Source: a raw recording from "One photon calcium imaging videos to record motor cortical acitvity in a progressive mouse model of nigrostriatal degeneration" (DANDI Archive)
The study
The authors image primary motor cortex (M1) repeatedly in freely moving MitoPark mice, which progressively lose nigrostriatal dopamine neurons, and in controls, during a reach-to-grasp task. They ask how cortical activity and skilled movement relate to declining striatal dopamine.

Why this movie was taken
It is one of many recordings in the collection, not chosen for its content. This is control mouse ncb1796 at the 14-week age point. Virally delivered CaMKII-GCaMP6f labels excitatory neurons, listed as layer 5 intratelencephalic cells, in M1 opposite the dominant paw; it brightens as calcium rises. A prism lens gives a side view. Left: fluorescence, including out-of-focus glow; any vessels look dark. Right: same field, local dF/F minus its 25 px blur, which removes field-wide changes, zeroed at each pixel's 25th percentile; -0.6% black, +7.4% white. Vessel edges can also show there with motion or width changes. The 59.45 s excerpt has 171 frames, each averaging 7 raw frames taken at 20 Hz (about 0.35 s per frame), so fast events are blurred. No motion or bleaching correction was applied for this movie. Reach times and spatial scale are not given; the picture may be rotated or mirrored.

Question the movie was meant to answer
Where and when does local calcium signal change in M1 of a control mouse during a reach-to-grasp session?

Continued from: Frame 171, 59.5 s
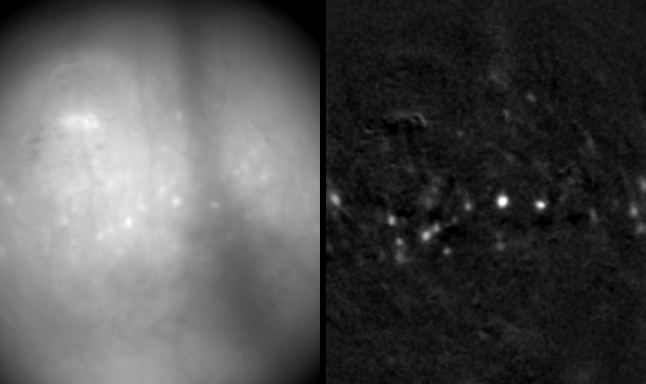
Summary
In this control mouse's M1, GCaMP6f reports calcium entering excitatory neurons as they fire. A shifting, sparse subset of neurons was active throughout, with continual turnover of members. A small group left of the vascular band led at 0.3–1.7 s, and a second on both sides lasted from about 3 to 9 s. New or returning cells dominated at 13–19 s. Upper tissue joined from about 23 to 30 s and again at 35–37 s, 41 s and 55–57 s, usually while the middle zone was active too. Onsets clustered in time somewhat more than shuffled traces predict, which fits shared input.

Within each episode, neighbours often started and stopped at different times, suggesting cell-specific input as well. Calcium signals faded slowly, typically halving in about 2 s and never in under 0.75 s; two other control recordings look alike. A glow lasting a second or two therefore need not mean continued firing; repeated rises and long plateaus, as in two core cells at 36–42 s, do suggest it. Abrupt tissue shifts at 51.4 and 58.1 s, probably from the animal's movement, were not followed by an obvious broad ensemble.

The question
The movie answers this partly. It shows where: mostly soma-sized sources in a middle zone on both sides of the vascular band, with intermittent upper sources and little clear activity deeper. The frames at 15.4, 36.4 and 59.5 s show this best, because edge texture is low and the strongest cells also stand out in raw fluorescence. It shows when only on the recording's own clock; onsets are resolved to about a third of a second, ends of firing less well because of slow fading. Field-wide changes, such as a rise of about 4% from 43 to 48 s, are left out of the local view. Without reach times, no episode can be assigned to reaching, grasping or rest. Movement makes weak sources unreliable, especially at 51.4 and 58.1 s. One control excerpt cannot address dopamine loss.

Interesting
1. Adjacent neurons at the band's right edge are recruited at different times: the upper soma rises at 13–15 s, the two below it rise together near 17.5 s and again at 30–32 s, and one of these sites stays below baseline from about 45 to 56 s. This could reflect mixed shared and private input. I am fairly confident of the pattern, less of the cause. Single-cell traces across many reaches, then interneuron silencing, would test it.

2. Dendrite-like streaks fade before their attached somata (by 33.9, 38.2 and 54.2 s). Calcium signals are also faster in dendrites than somata of visual-cortex layer 5 cells (PMC6974354), but dendritic input may end first, or an overlapping cell may contribute, especially at 38.2 s. Confidence is moderate to low, since the streaks reach only 1–2% and focus hides faint processes. Two-photon imaging of soma and dendrite together would help.

3. Upper sources are compact and brighten separately (24.8, 36.4 s). Tuft branches of one layer 5 cell are strongly correlated in visual cortex (r about 0.92, PMC6974354), whereas four upper sources here correlate weakly or negatively at 21–33 s, so they more likely belong to several cells, as shallower somata or different cells' dendrites. Confidence is moderate for separate cells, low for which structure. Post-hoc histology with layer markers, aligned to the prism face, would decide.

